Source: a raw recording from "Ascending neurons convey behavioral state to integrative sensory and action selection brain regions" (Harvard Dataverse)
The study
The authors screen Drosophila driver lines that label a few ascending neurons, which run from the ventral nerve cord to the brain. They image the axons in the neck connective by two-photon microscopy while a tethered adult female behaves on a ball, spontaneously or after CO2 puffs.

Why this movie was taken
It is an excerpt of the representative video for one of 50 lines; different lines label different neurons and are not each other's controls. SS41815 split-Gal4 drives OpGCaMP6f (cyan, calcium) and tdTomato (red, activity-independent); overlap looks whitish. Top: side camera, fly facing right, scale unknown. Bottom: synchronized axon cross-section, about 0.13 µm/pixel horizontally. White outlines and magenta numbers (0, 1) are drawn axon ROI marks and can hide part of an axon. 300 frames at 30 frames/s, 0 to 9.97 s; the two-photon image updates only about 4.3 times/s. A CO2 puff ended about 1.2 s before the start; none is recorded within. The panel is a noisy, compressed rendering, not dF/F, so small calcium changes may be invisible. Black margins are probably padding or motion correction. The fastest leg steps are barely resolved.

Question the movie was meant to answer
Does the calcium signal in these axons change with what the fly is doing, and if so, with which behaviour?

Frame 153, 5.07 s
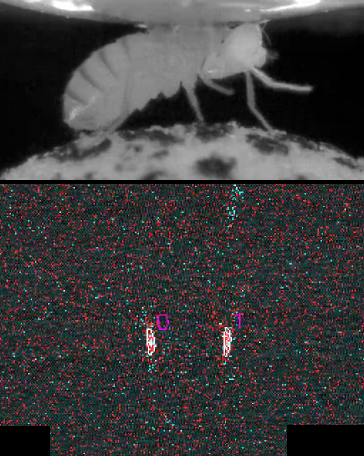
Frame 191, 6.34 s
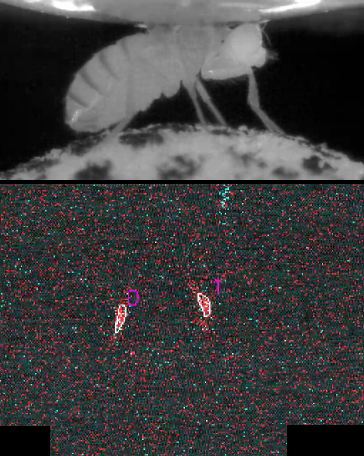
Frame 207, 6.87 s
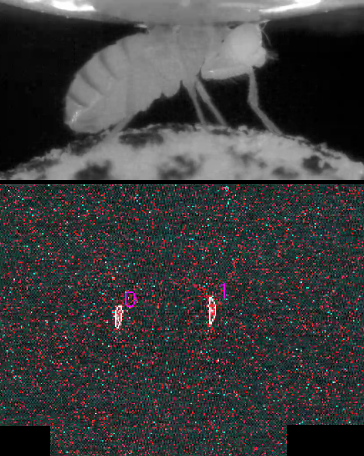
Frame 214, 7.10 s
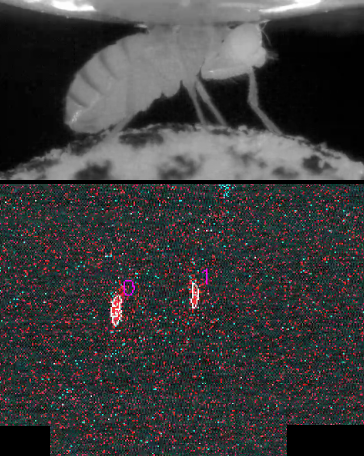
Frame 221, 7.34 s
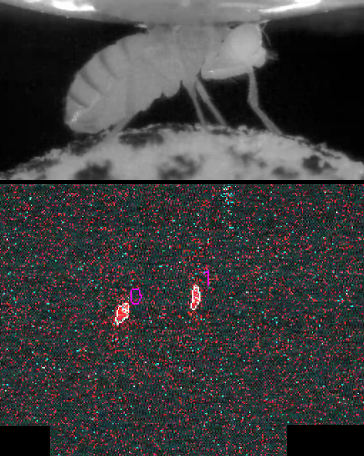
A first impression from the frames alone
One-sided OpGCaMP6f rise in axon 0 as walking stops, over before the paired foreleg lift. Seen: axon 0 turns whitish for three two-photon updates (5.27-5.93 s) and the signal spreads past its outline at 5.50 s. Axon 1 stays narrow and mostly tdTomato. The ball halts in stages from about 4.9 to 5.6 s, and both forelegs lift only from 6.03 s. Known: GCaMP6f reports calcium entry linked to firing, while tdTomato does not follow calcium. Inference: one neuron of a probable pair may signal the halt, an asymmetric leg adjustment or turn, preparation for the foreleg lift, or something off camera. Walking, standing and abdominal bending do not explain it, because each occurs elsewhere without such a signal. A structure carried into the section remains a rival, because tdTomato widens too.

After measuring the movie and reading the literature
Brief one-sided axon brightening late in fly walking
Once, in one fly, one of two marked nerve fibres looked brighter and wider near the end of walking, but its activity-independent dye widened too and the brightening came with renewed steps, so this single event does not show a "stop" signal.

First, what could not be tested: the original claim needs unclipped OpGCaMP6f/tdTomato ratios and repeated stops with measured ball yaw in this line. None is available. The substitutes I could run mostly came out against it.

Seen: in 1 event, in 1 of 2 axons of 1 fly, axon 0 brightens for three updates (171, 168, 156 against a median of 119; highest other 151). In the same updates its tdTomato profile doubles in area. As tdTomato does not follow calcium, the section itself changed. Once area, position and off-axon background are removed, the excess is +17, +15 and +4 with an SD of 14.5, smaller than three other updates. Still, the first update is equally wide without whitening, so some calcium rise remains likely.

It is not a halt signal as described. The ball had stopped at frames 148-152, and the first bright update accompanies renewed walking at about 153-162. The only other clean halt (1.7-2.1 s) lacks it: 0 of 1.

Nor is it clearly one-sided. Green builds up in 2 of 2 axons through the second walking period and declines in rest; axon 1 has a larger, earlier peak. The event's left-right difference ranks third of 41 windows, behind two in motionless rest. A crude yaw proxy does not track that difference (r = 0.20, p = 0.33), a weak test.

The locomotor reading has limits. It holds in 1 of 2 walking periods: during the first, green is lowest (94/92). The smoothed correlation between axons (0.77) is not significant against circular shifts (p = 0.11), although it is after area and position are removed; fits to leg motion need a long, post hoc time constant. Whether the build-up is neural, locomotor or drift is inferred, not shown.

Excerpting matters: this 10 s window was chosen from the authors' fluorescence traces, so it favours large events; display clipping, compression, drawn outlines and a single optical section could all exaggerate one profile. No time averaging beyond the held 4.3 Hz updates was visible.

Nearest work is the source paper (PMC10076225, opened): most ascending neurons encode walking, some pairs turning. DNa01 (PMC6197219, opened) shows one-sided turn events; BRK neurons (PMC11446846, opened) ramp before grooming, which does not follow here. Little is left as new. I commit, at about 50%, to a modest late-walk calcium rise exaggerated by a changing cross-section; mainly section change is next, at 28%.

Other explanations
1. Mainly section change or tissue movement (about 28%). For: tdTomato area doubles; residuals fall to about 1 SD once area, position and background are removed; the 5.50 s panel looks sheared and the cyan structure at the top is displaced. Against: equally wide but unwhitened profile at frame 1, although that is at another position and time.
2. Turn or asymmetric-leg signal (about 10%). For: known for other pairs; the left-right difference is among the top 3 of 41 windows. Against: crude yaw proxy r = 0.20, p = 0.33 (n = 26), lags 0.03 and -0.25; two equal or larger differences occur in motionless rest. One camera measures yaw poorly, so the test is weak.
3. Halt command or report (about 4%). Against: first bright update comes with renewed walking; 0 of 1 other clean halt shows it.
4. Preparation for the paired foreleg lift (about 3%). For: precedes it; BRK neurons ramp before grooming (PMC11446846). Against: one event, one side, no grooming bout follows.
5. Off-camera cause or late CO2 effect (about 5%), untestable here.

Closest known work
Nearest: PMC10076225 (opened, source): same preparation, reporter and dataset; most ANs encode walking, and turn ANs (SS51046) are asymmetric. Differs: many events with measured ball rotation; not this line in detail. Left as new: only one unreplicated, size-confounded left-right difference.
PMC6197219 (opened): DNa01 left and right activity follows walking and one-sided events follow turns. Differs: descending neurons, about 1,650 events per side.
PMC11446846 (opened): BRK ascending neurons are recruited in a subset of halts, with grooming or ball-pushing, ramping before grooming. Differs: other cells, repeated events, causal tests.
PMC10168698 (abstract only): walk- and turn-related brain activity.
No paper found on SS41815.

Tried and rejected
First outline segmentation failed on small profiles and was replaced by convex hulls. Ball flow limited to 14 px/frame was redone with a larger range. Yaw proxy: no relation. Position alone: updates 75 and 103 at the same height have green 103 and 93. A background measure that included the axons and outlines nearly abolished the event (+8, +3, -7); I reject it as contaminated and give the axon-excluded version (+17, +15, +4), which still weakens the event. My earlier statement that red area doubles only in the event was wrong: frame 1 is as large. Positive control: in SS41605 an axon seen turning cyan rises from 78-80 to about 190 on the same kind of measure.

